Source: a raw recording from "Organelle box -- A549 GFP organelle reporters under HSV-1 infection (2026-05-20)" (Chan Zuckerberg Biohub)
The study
Live A549 human lung adenocarcinoma cells, each well carrying one GFP-tagged organelle marker, were left uninfected or infected with mCherry-tagged herpes simplex virus 1 (HSV-1) at MOI 3 and imaged on a spinning-disk confocal. The collection allows organelles to be compared with and without infection. For this marker there are 9 uninfected fields (well D5) and 16 infected fields (well C5); fields of one well may overlap and are not independent replicates.

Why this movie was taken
It is one uninfected control field. Top left: GFP-RAB11A, marking recycling endosomes (maximum projection, which may not span the whole cell depth). Top right: label-free phase, one plane. Bottom left: the virus's mCherry channel, one plane; no virus was added to this well. Bottom right: Hoechst (DNA), one plane. There are 8 frames, at 0, 3, 6, 9, 12, 15, 18 and 21 h after virus was added to the infected wells; 0.349 µm per pixel. Cells can move, divide or detach unseen between frames. Contrast is fixed, with gamma 0.7 for fluorescence; the brightest parts can saturate. Bleaching, drift and focus are uncorrected. The field was not chosen for what it shows and may be uneventful.

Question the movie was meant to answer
Without virus, do the RAB11A signal, the cells and their nuclei change over 21 h, and if so how?

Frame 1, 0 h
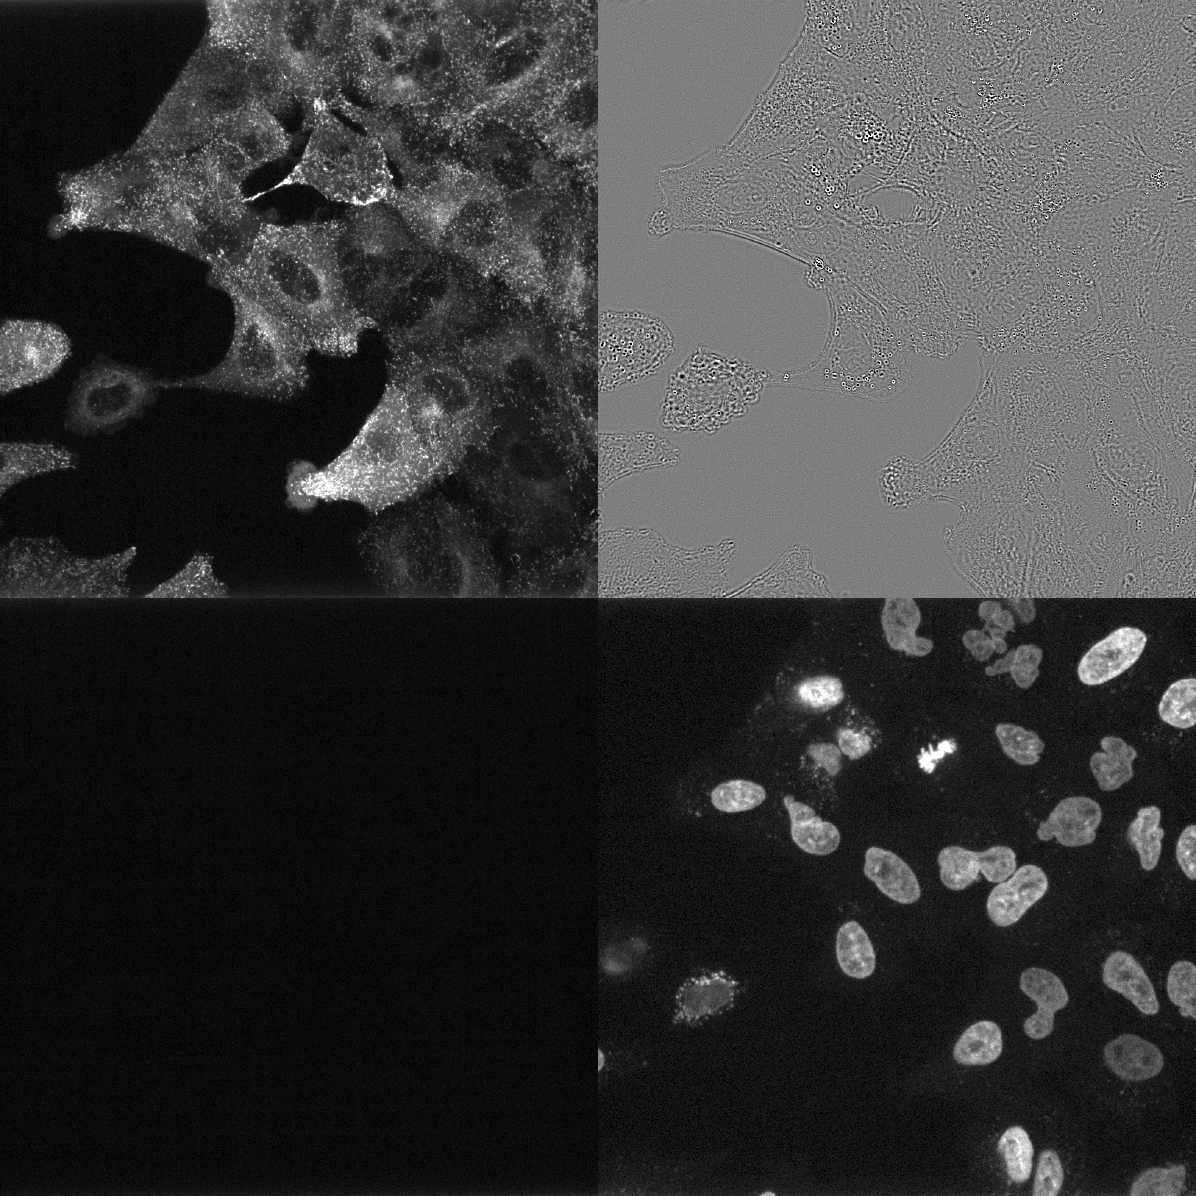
These A549 lung epithelial cells constantly take up membrane and receptors and send much of it back to the surface. RAB11A, a small GTPase, marks the recycling endosomes on that route; in other cells they often cluster near the centrosome and move along microtubules to the surface. In other work, HSV-1 takes envelope from recycling endocytic membranes and needs RAB11 to do so (PMC8262985), so this uninfected well gives the baseline of growth, division and movement. The mCherry channel is dark, as expected.

At 0 h the cells form a spread, joined sheet with a free edge, beside a few more isolated cells; about a third of the field is open. GFP-RAB11A marks many small puncta throughout the cytoplasm over a diffuse pool, and is largely excluded from nuclei. It is denser beside some nuclei and at several cell tips on the free edge, perhaps because recycling is directed there, although thickness also adds to a projected signal. Brightness differs widely between cells, probably reflecting expression.

The population is cycling: one cell has condensed chromosomes in an irregular plate, consistent with prometaphase or metaphase, and has partly pulled away from its neighbours, leaving thin attachments. Many interphase nuclei are lobed or dumbbell-shaped, so irregular nuclei exist here without virus. A RAB11A-dim, granular cell, joined to the sheet only by a thin process, has many Hoechst-positive cytoplasmic specks, possibly dye in lysosomes. Two small nuclei inside the sheet have fewer specks around them, so specks alone do not mark a stressed cell.

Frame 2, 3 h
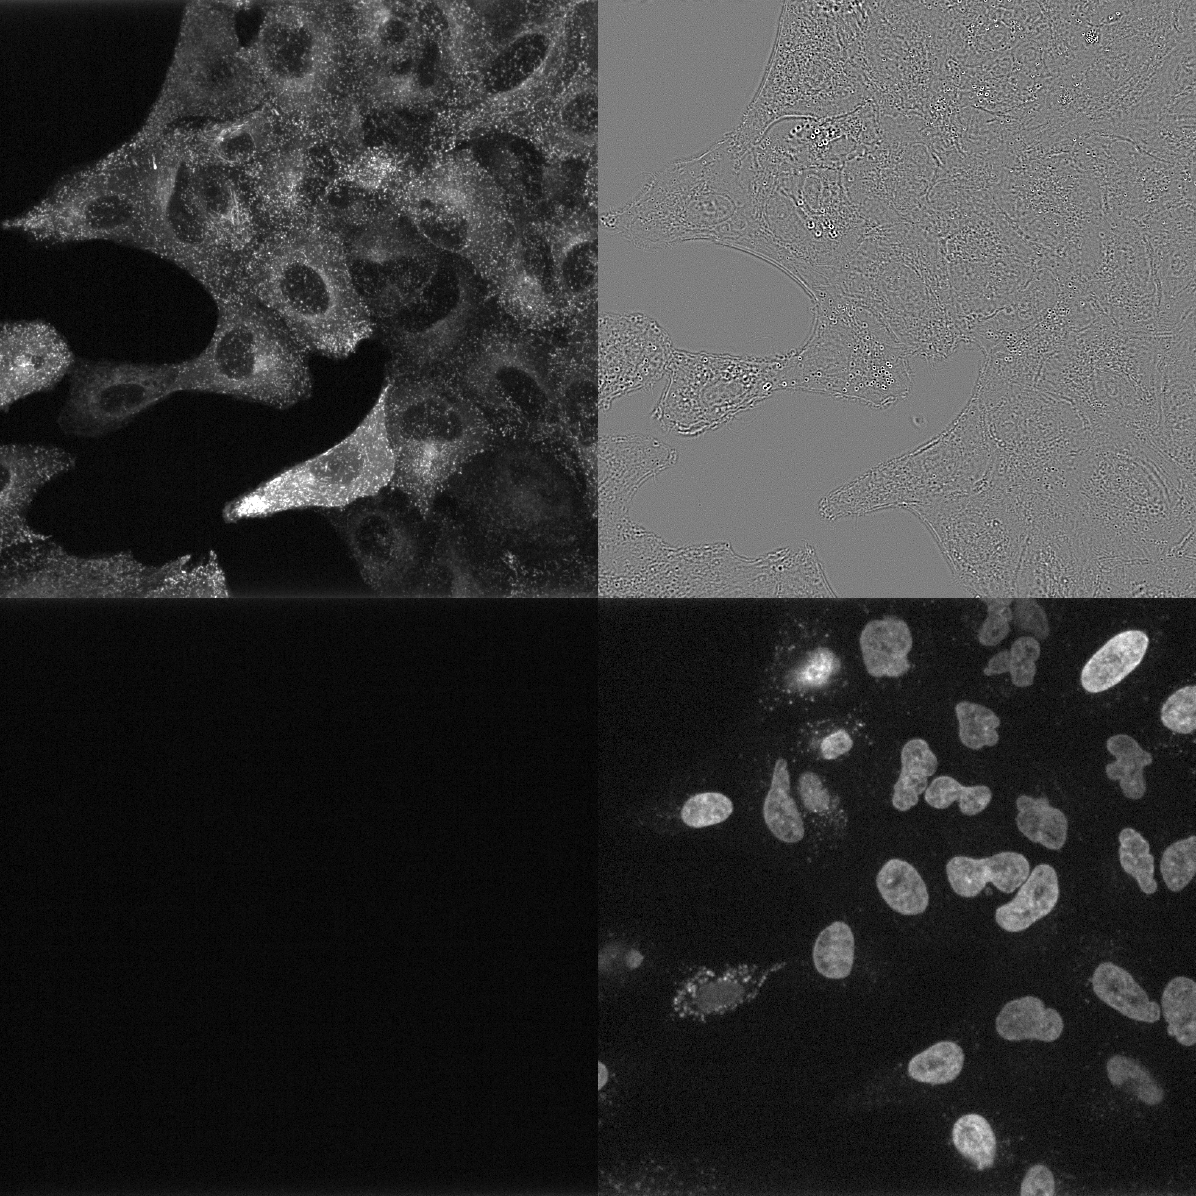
Mitosis has probably finished and its daughters have rejoined the sheet: the condensed plate is gone, two lobed interphase nuclei lie close together near its position, and the gaps around the dividing cell have closed. Both probable daughters are already lobed, so division may create some of this irregularity, perhaps through uneven chromosome alignment or envelope reassembly. Shape also changes in interphase: a dumbbell nucleus near the free edge is now compact and notched, suggesting that cell movement and cytoskeletal forces reshape it, although rotation could contribute.

Edge cells are migrating into open space. The brightest one has lengthened, its nucleus has moved outward and its rounded tip has become a tapered protrusion dense in RAB11A. This fits recycling directed to the advancing end, though thickness remains an alternative.

The granular cell has spread and broadened its contact with the neighbouring cell, weakening the suggestion of stress despite its persistent Hoechst specks. RAB11A remains punctate elsewhere, and mCherry stays dark.

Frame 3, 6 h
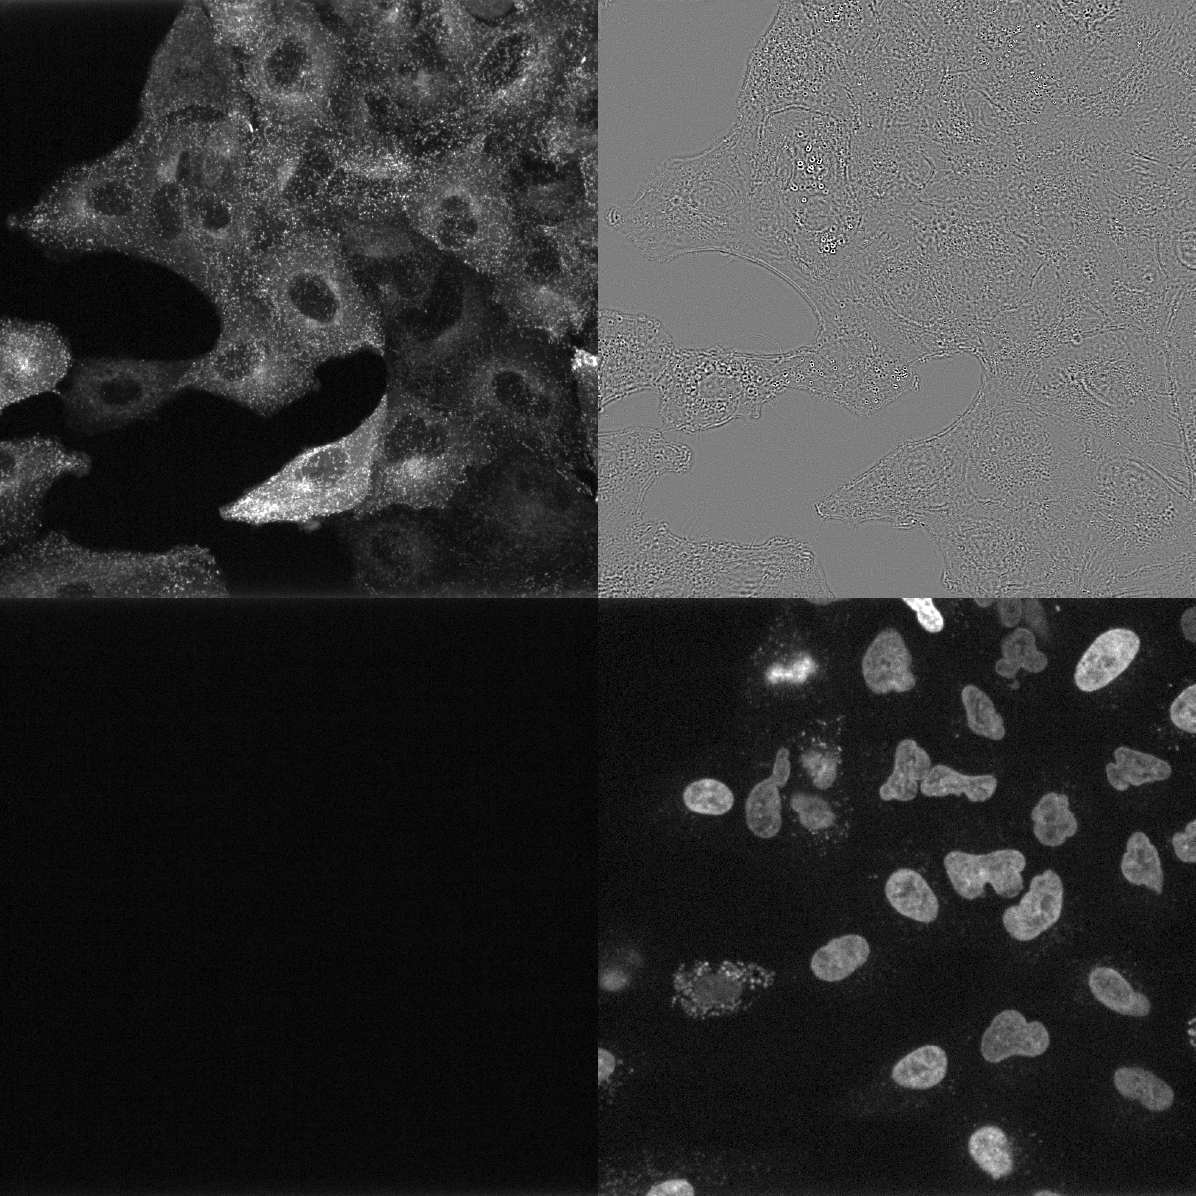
The edge cells are now broadening more than advancing. The brightest cell's tip has hardly moved, while its nucleus has shifted further toward it and its front has widened. RAB11A is less concentrated at that tip, now only slightly above the cell body, as it is at two other edges that were dense at 3 h. Tip enrichment is therefore fading. Recycling may follow changing protrusions, but flattening would also dim a projected signal. Another edge cell has met its neighbour across the small gap, narrowing it.

The sheet is still cycling: at the far edge, a large interphase nucleus has given way to condensed chromatin, mostly out of view, and narrow gaps with a RAB11A-bright border have opened where that cell was spread. It has probably entered mitosis and pulled away from its neighbours.

Other nuclei keep deforming without dividing: two dumbbells have wider necks, while a teardrop nucleus has pinched into a bulb and narrow lobe. This reshaping probably reflects cytoskeletal forces on compliant envelopes. One speck-surrounded nucleus is larger and dimmer, perhaps as its cell flattens. A bright, hazy nucleus has elongated irregularly; early mitosis, damage or focus could explain it.

The granular cell survives, and mCherry stays dark.

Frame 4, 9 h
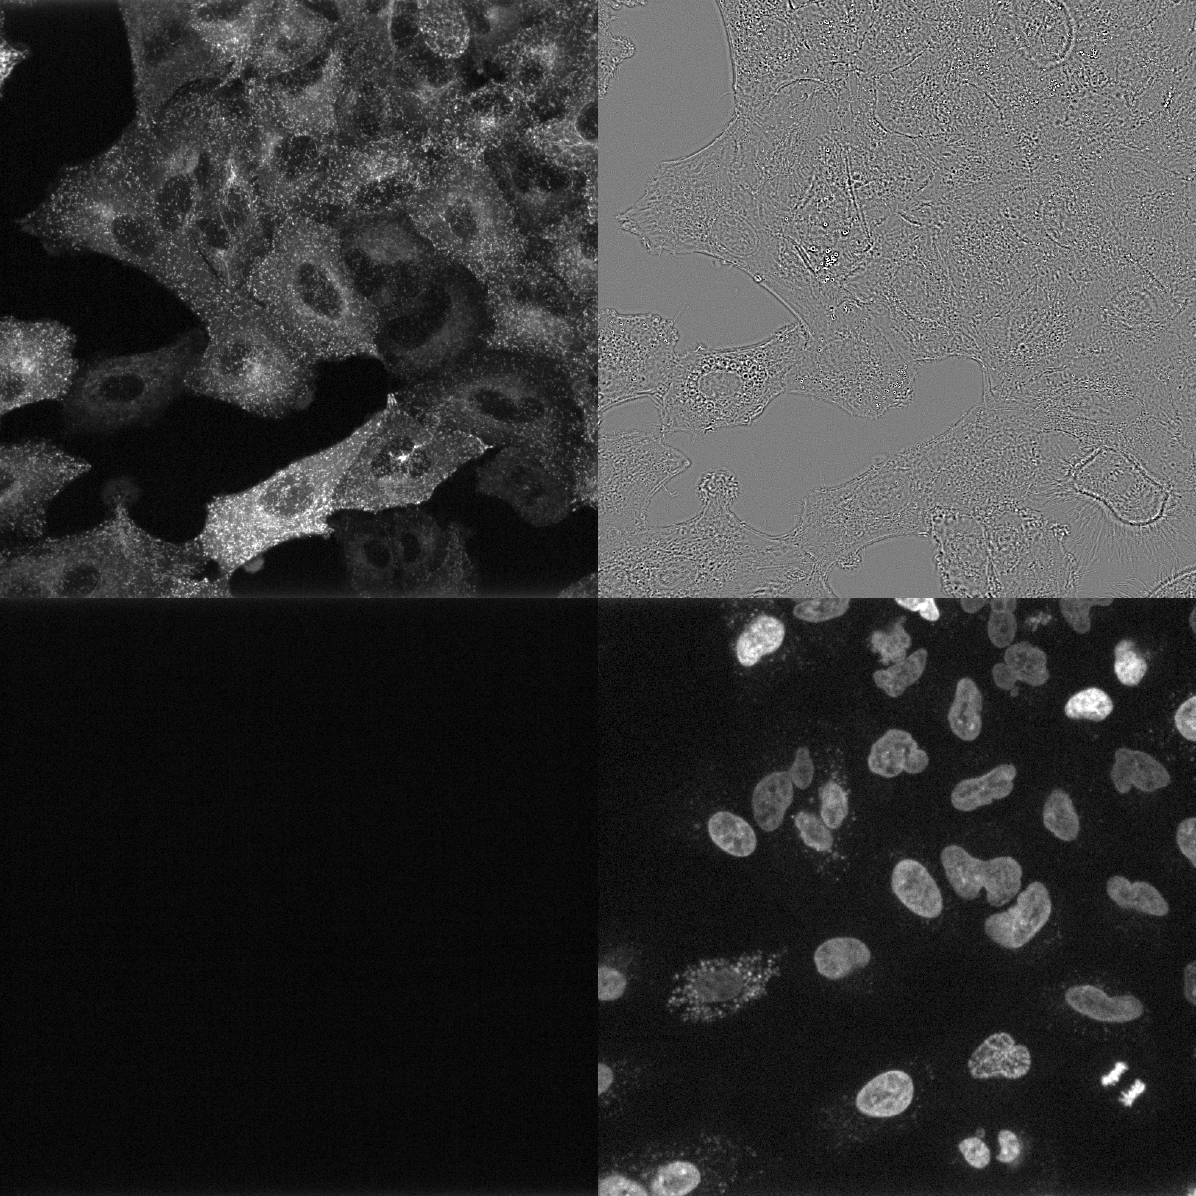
Several cells are now in or just past division, at different stages, so this uninfected sheet is still cycling. Near its lower edge, one cell is in anaphase: its condensed chromosomes form two parallel sets, and a gap has opened beside it where it rounded and withdrew. A neighbour's lobed nucleus has condensed into threads within a nuclear outline, indicating prophase. Its RAB11A has gathered into a bright focus with radiating strands beside the nucleus, probably recycling endosomes drawn along microtubules to the centrosome; in mammary epithelial cells, recycling endosomes are recruited to the centrosome as mitosis begins (PMC11321699). Two compact nuclei beneath it, one with a small DNA fragment nearby (possibly a micronucleus), are probably new daughters, as are two bright nuclei replacing one large one deeper in the sheet. Behind the upper free edge, two irregular nuclei lie where one large nucleus was, probably another division. Near the top, another cell has rounded, with faint condensed DNA.

The brightest cell resumes its advance and meets the cell across the gap with a broad front. Its front is no longer enriched: RAB11A there is no denser than around its nucleus, so this advance does not need a RAB11A-dense tip.

The earlier hazy nucleus is probably the nearby smooth, interphase one, weakening the damage reading. mCherry stays dark.

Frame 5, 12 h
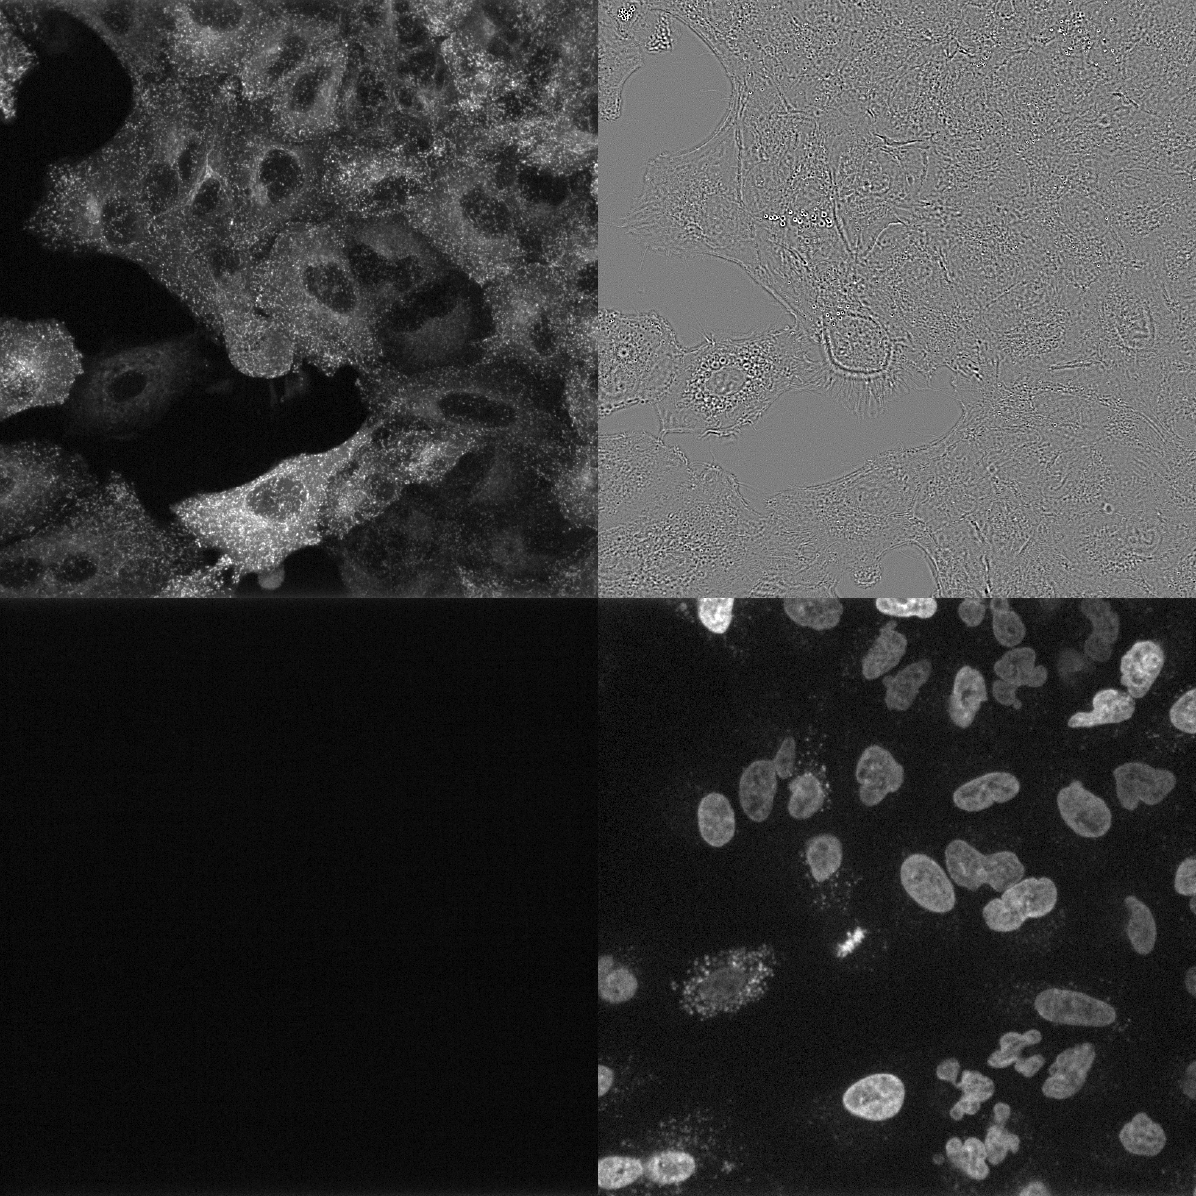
Most of the divisions caught at 9 h have ended, and the daughters are spreading back into the sheet while another cell divides. The anaphase sets have probably become two larger, well-separated interphase nuclei. The prophase cell has left two multilobed nuclei, and its RAB11A focus and strands have given way to scattered puncta and looser perinuclear patches. That fits recycling endosomes dispersing from the spindle-pole region after mitosis. The two compact daughter nuclei beneath have also become lobed, strengthening the idea that irregularity arises as envelopes reform, although the smoother anaphase daughters show it does not always follow.

At the free edge, a cell with a smooth nucleus at 9 h has rounded up on retraction fibres with a metaphase plate. Its RAB11A is diffuse and finely punctate, without an obvious bright focus.

The brightest cell's front extends farther into the opening, but RAB11A is now sparser along it than around the nucleus. Either recycling is not focused on this front or the spreading margin has thinned; in both cases advance and tip enrichment have come apart. Respreading closes gaps behind it. The granular cell persists, and mCherry stays dark.

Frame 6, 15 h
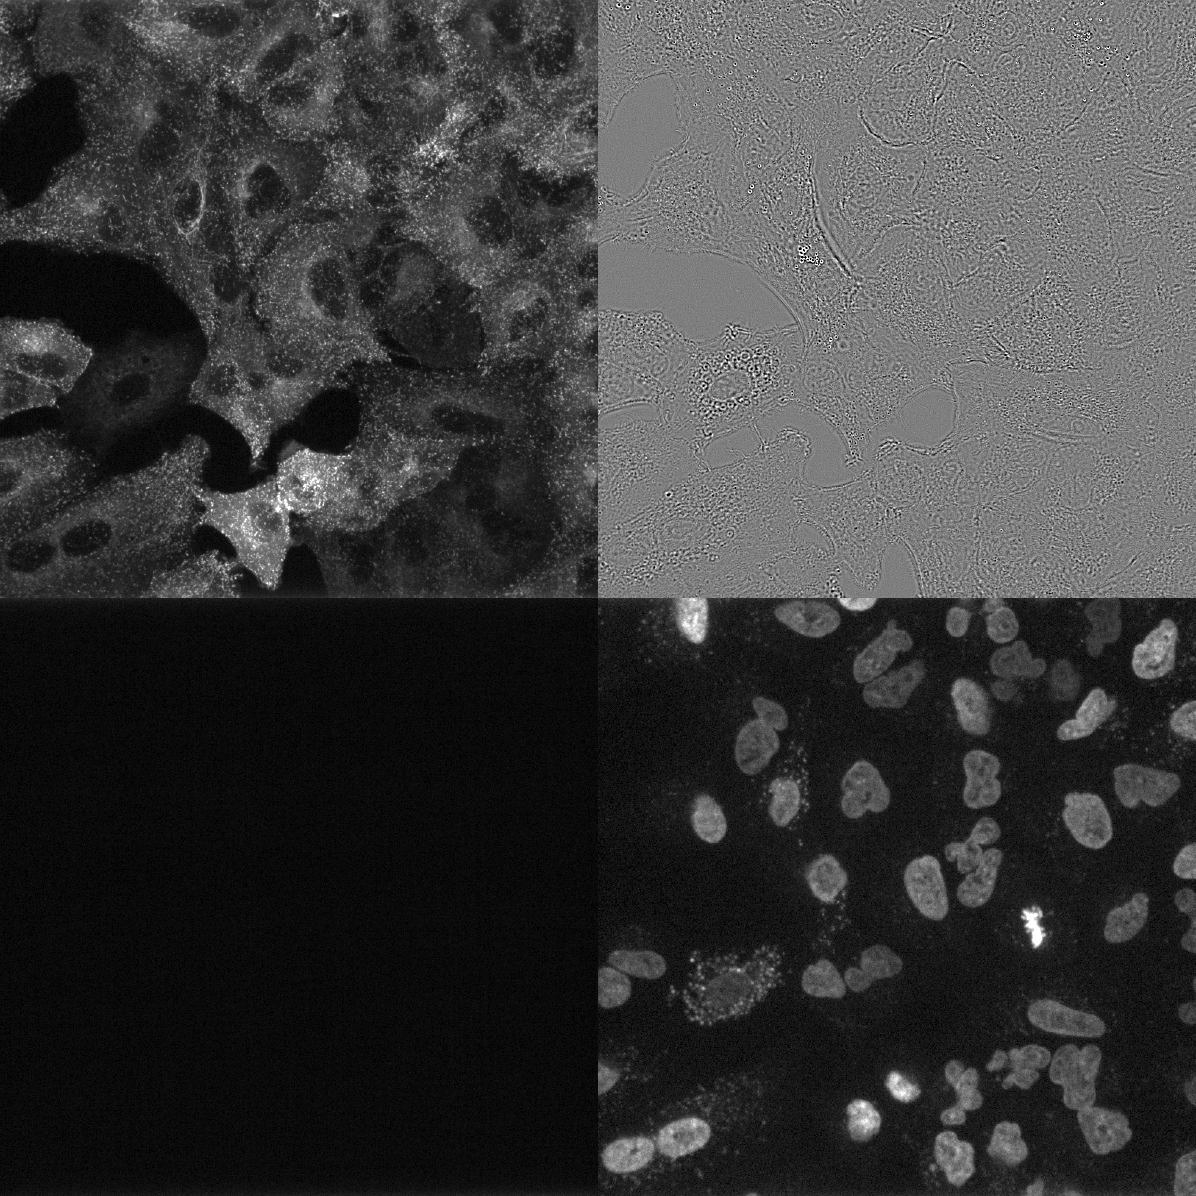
Division has spread to the migrating edge. The brightest cell has almost certainly divided: its single large nucleus is now two small, bright ones in two equally RAB11A-rich cells. Their compact chromatin suggests recent mitotic exit. The parent's broad front is gone and gaps lie beside one daughter, as expected if mitotic rounding interrupted its advance. That daughter is already spread and angular; RAB11A is dense around the other's nucleus, either endosomes still gathered after mitosis or a thicker cell body.

The 12 h metaphase cell has probably left one compact and one lobed nucleus, so sisters need not share a shape. Respreading there has sent a tapered protrusion across the opening toward the bright daughters. Deeper in the sheet, two adjoining RAB11A-dim cells are dividing close together in time. One nucleus has condensed into a metaphase plate. The other, a single notched nucleus at 12 h, is now two tightly packed lobed bodies, probably daughters of a mitosis missed between frames, though pinching of one nucleus could look similar.

The granular cell has broadened and apparently touches the sheet, while the upper opening shrinks. mCherry stays dark.

